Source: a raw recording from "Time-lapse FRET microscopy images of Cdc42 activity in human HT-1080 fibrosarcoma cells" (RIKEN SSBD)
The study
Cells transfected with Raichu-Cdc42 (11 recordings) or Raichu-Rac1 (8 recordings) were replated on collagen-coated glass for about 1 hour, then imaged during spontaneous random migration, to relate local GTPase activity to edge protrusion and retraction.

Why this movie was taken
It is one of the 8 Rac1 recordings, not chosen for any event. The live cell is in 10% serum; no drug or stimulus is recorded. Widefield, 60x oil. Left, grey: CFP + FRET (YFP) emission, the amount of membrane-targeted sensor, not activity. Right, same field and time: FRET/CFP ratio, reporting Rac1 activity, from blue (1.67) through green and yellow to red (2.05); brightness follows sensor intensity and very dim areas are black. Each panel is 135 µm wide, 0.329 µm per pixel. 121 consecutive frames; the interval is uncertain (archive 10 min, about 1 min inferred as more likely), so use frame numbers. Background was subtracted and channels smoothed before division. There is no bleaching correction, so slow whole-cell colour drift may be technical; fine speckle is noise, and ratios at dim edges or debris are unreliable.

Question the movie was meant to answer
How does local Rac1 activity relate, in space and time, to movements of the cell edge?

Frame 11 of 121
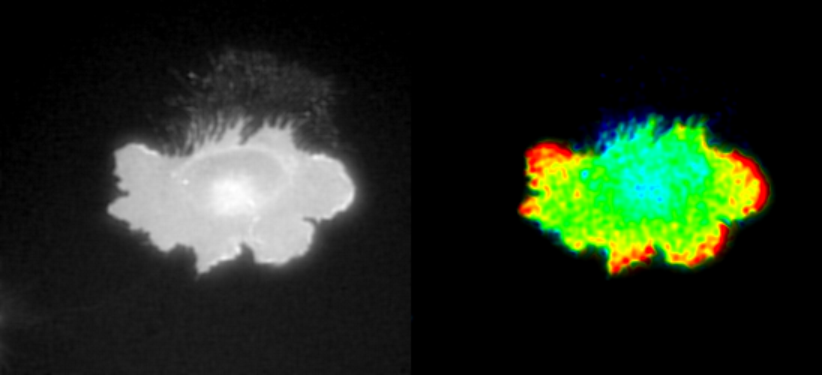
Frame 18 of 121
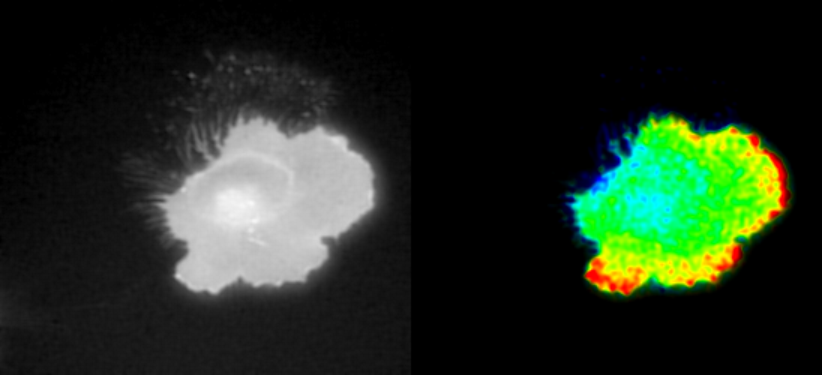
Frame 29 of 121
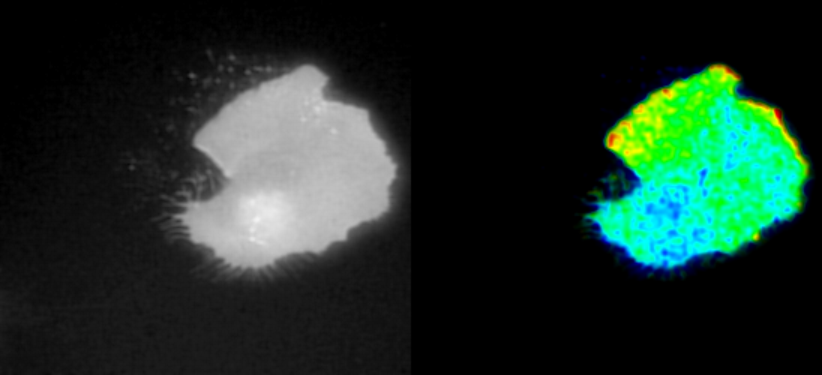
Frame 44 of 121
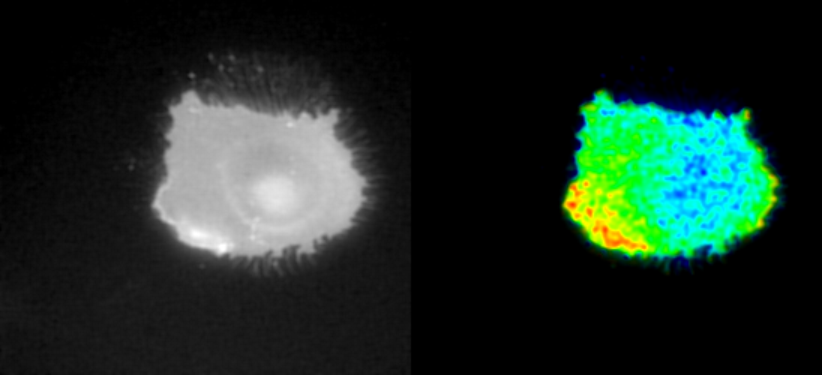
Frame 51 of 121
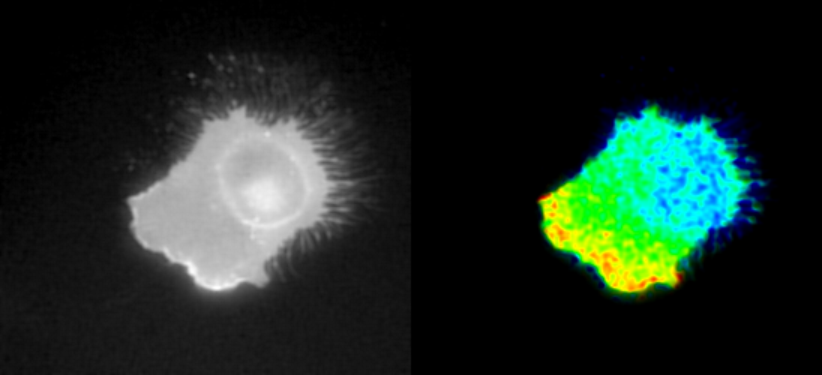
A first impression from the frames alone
Ageing fronts lose interior Rac1 activity first and keep a thin active rim until last. Seen: the right lobe has a broad active zone at 11-14, a narrower one at 21, only a thin rim over a low interior at 25-29, and almost none at 31. The upper arm is broadly active at 66-73, keeps a rim at 76-79, and is low by 86-88. The left front is broad at 107-110 and down to short rim stretches at 118-121. At 28-29 the older right edge has a thin rim while the younger upper-left lobe is broadly active, so both profiles coexist in one cell. Inference: GAP activity or loss of a diffusible activator may advance outward from the interior, while edge-bound GEFs persist longest, so profile width could report front age or predict its end. Caveats: falling overall ratio against a fixed scale could leave only peaks visible; the lower-right crescent (55-62) is thin while still growing.

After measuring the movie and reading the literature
Fading cell fronts dim slightly earlier inside
In one crawling cancer cell, three chosen fading fronts lost Rac1 signal behind the edge one or two imaging frames before the edge itself, but no such order held when all fronts of three other cells were pooled, and a thin active rim was not a dependable sign of an old front.

When this HT-1080 cell gives up a front, does Rac1 go quiet inside first, leaving a live rim that marks an old front? The tests against the broad claim come first. Pooled over all fronts, no interior lead over the rim is shown in 0 of 3 other Rac1 cells, though planted leads were recovered. Front width predicts edge arrest in the claimed sense in 2 of 4 cells, the opposite in 1, and not in the original cell; it shrinks with age in 2 of 4. A mechanism test cannot be run: no GAP, GEF or perturbation is recorded.

What is seen is narrower. In 3 of 3 named fronts, signal 4-7 um behind the edge reached half-fall 1.4-1.7 frames before the outer 2 um, and normalisation kept the order, though the right-lobe interval touches zero. The active zone narrowed in 2 of 3, to 3.5-4.5 um; the left front steepened but stayed broad. Over all 20 declines of this cell, signal at 7-11 um led that at 2-4 um by about a frame (12 earlier, 0 later), in decline but not in birth. That is a real point for the first reader, weaker without normalisation (-0.38 [-1.07, 0.06]).

Could processing make it? Partly. Early right-lobe rim values are clipped at red, which delays apparent rim loss, and the fixed colours turn a largely parallel fall into a shrinking zone. Smoothing, and choosing events on the rim, also favour it. Edge brightness in the ratio depends on image direction, but correcting a fitted offset of about 0.1 pixel left the timings unchanged, so that explanation fails for the order. The cell body did not draw nearer as right-lobe and arm interiors fell.

The better-supported view is that a front's Rac1 falls largely as a unit around the time the edge slows, with a small inside-first component in this cell. Of 77 declines in four cells, 25 led inside, 17 lagged and 35 were together. Small sets of broad fronts in two other cells lean toward an inside lead and one does not, so a limited version stays open. A small lobe, thin from birth and advancing for 16 frames, shows that a thin rim need not mean age.

Nearest in print, fibroblast Rac1 focuses at the edge, persists through stalling and switches off at retraction; the edge-first lag is in the matched paper. Only the depth order in this cell is left as new. It needs registered, unclipped channels and many broad fronts.

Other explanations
1. General inside-out switch-off, GAP or activator loss advancing outward (about 12%). For: 3 of 3 named fronts, deep lead in the main cell on fall only, two small broad-front subsets. Against: pooled fronts of 0 of 3 other cells; mechanism not imaged; the published gradient-shaping GAP is at the cell tip.
2. Imaging or analysis alone (about 15%): clipping, the smoothing, direction-dependent rim, and choosing events. For: clipping delays rim loss; picking events on the rim gives -0.64 [-1.11, -0.19], on the interior -0.14 [-1.12, 0.37]. In the right lobe 2-4 and 4-7 um fall together. Against: offset correction changes nothing; arm and left leads remain outside the outer 2 um.
3. Thick cell body moving under the front (about 3%). Against: in the fall, the brightest body point to edge distance did not shrink before the interior fell in right lobe or arm (right 35 to about 45 um, arm 42 to 49); left fell only 48 to 43.5 late. Brightest point is a proxy, not thickness.
Separate claim, width reports age or predicts the end (not exclusive of the above; about 7% as a general rule). Age vs interior/rim fraction rho: -0.17, +0.30, -0.15, +0.10 for main, 02, 07, 04: 2 of 4 in the claimed sign. Fraction vs time to arrest with rim and speed held fixed: main 0.07 [-0.13, 0.25], cell02 0.28 [0.07, 0.43], cell07 -0.18 [-0.33, -0.02], cell04 0.25 [0.11, 0.36]: 2 of 4 support it, 1 opposes. To rim loss: -0.01 [-0.21, 0.26], 0.35 [0.18, 0.48], -0.12 [-0.29, 0.03], 0.17 [0.03, 0.32]. Unadjusted, main to arrest 0.22 [0.02, 0.41].
Bleaching drift as sole cause is rejected: order survives frame-wise normalisation.

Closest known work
PMC4766498 is nearest (opened, passages): in REF52 fibroblasts Rac1 focuses at the edge in protrusion, stays on in stalling, and the edge zone goes off at retraction as a distal zone appears. Same: focused edge activity persisting to stall. Differs: drug/PDGF-driven; distal Rac1 rises at retraction.
PMC8942371 (opened, passages): Rac1-GTP at 1-10 um depth around protrusion and retraction events, mostly within 2 um. Same: depth-by-time map. Differs: no front-age or width measure in passages read.
PMC6240110 (opened, passages): Rac1 gradient extent shaped by beta2-chimaerin at the tip; extent governs speed. Same: width matters. Differs: not the decay of single fronts in passages read.
PMC2573959 (opened, passages): HT-1080 Raichu at 1-min intervals; morphology leads Rac1/Cdc42 by 6-8 min. Edge segments only in passages read.
PMC10724141 (opened, passages): Rac tightly coupled to protrusion, edge signal, no significant delay.
PMC4669460 (opened): as above.
Left as new: only the small depth order during decline in one cell.

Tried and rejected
My first draft blamed a channel offset; the correction test came out against that, so the claim is withdrawn. The cell-body rival was also weakened by a check. Choice of events matters. Long-lived fronts alone, 4-7 um vs rim: -0.35 main, +0.48 cell02, -0.42 cell07 (n=4), -0.72 cell04. Fall versus birth, 4-7 um vs rim: the main cell has a lead in birth too (-0.34 [-0.90, -0.24], n=14), so that band is not specific to ageing; only 7-11 um is. Un-normalised pooled fall in the main cell is -0.20 [-0.83, -0.07] (n=19). Nearest-edge depth bands were too sparse and replaced by rays. The lower-right crescent box mixed in other edge and is not a clean test. Half-depth replaced an exponential fit, as profiles often did not decay to the reference. A check failed on syntax. Not possible: raw registered CFP and FRET channels, unclipped ratios, GAP/GEF imaging, perturbation.

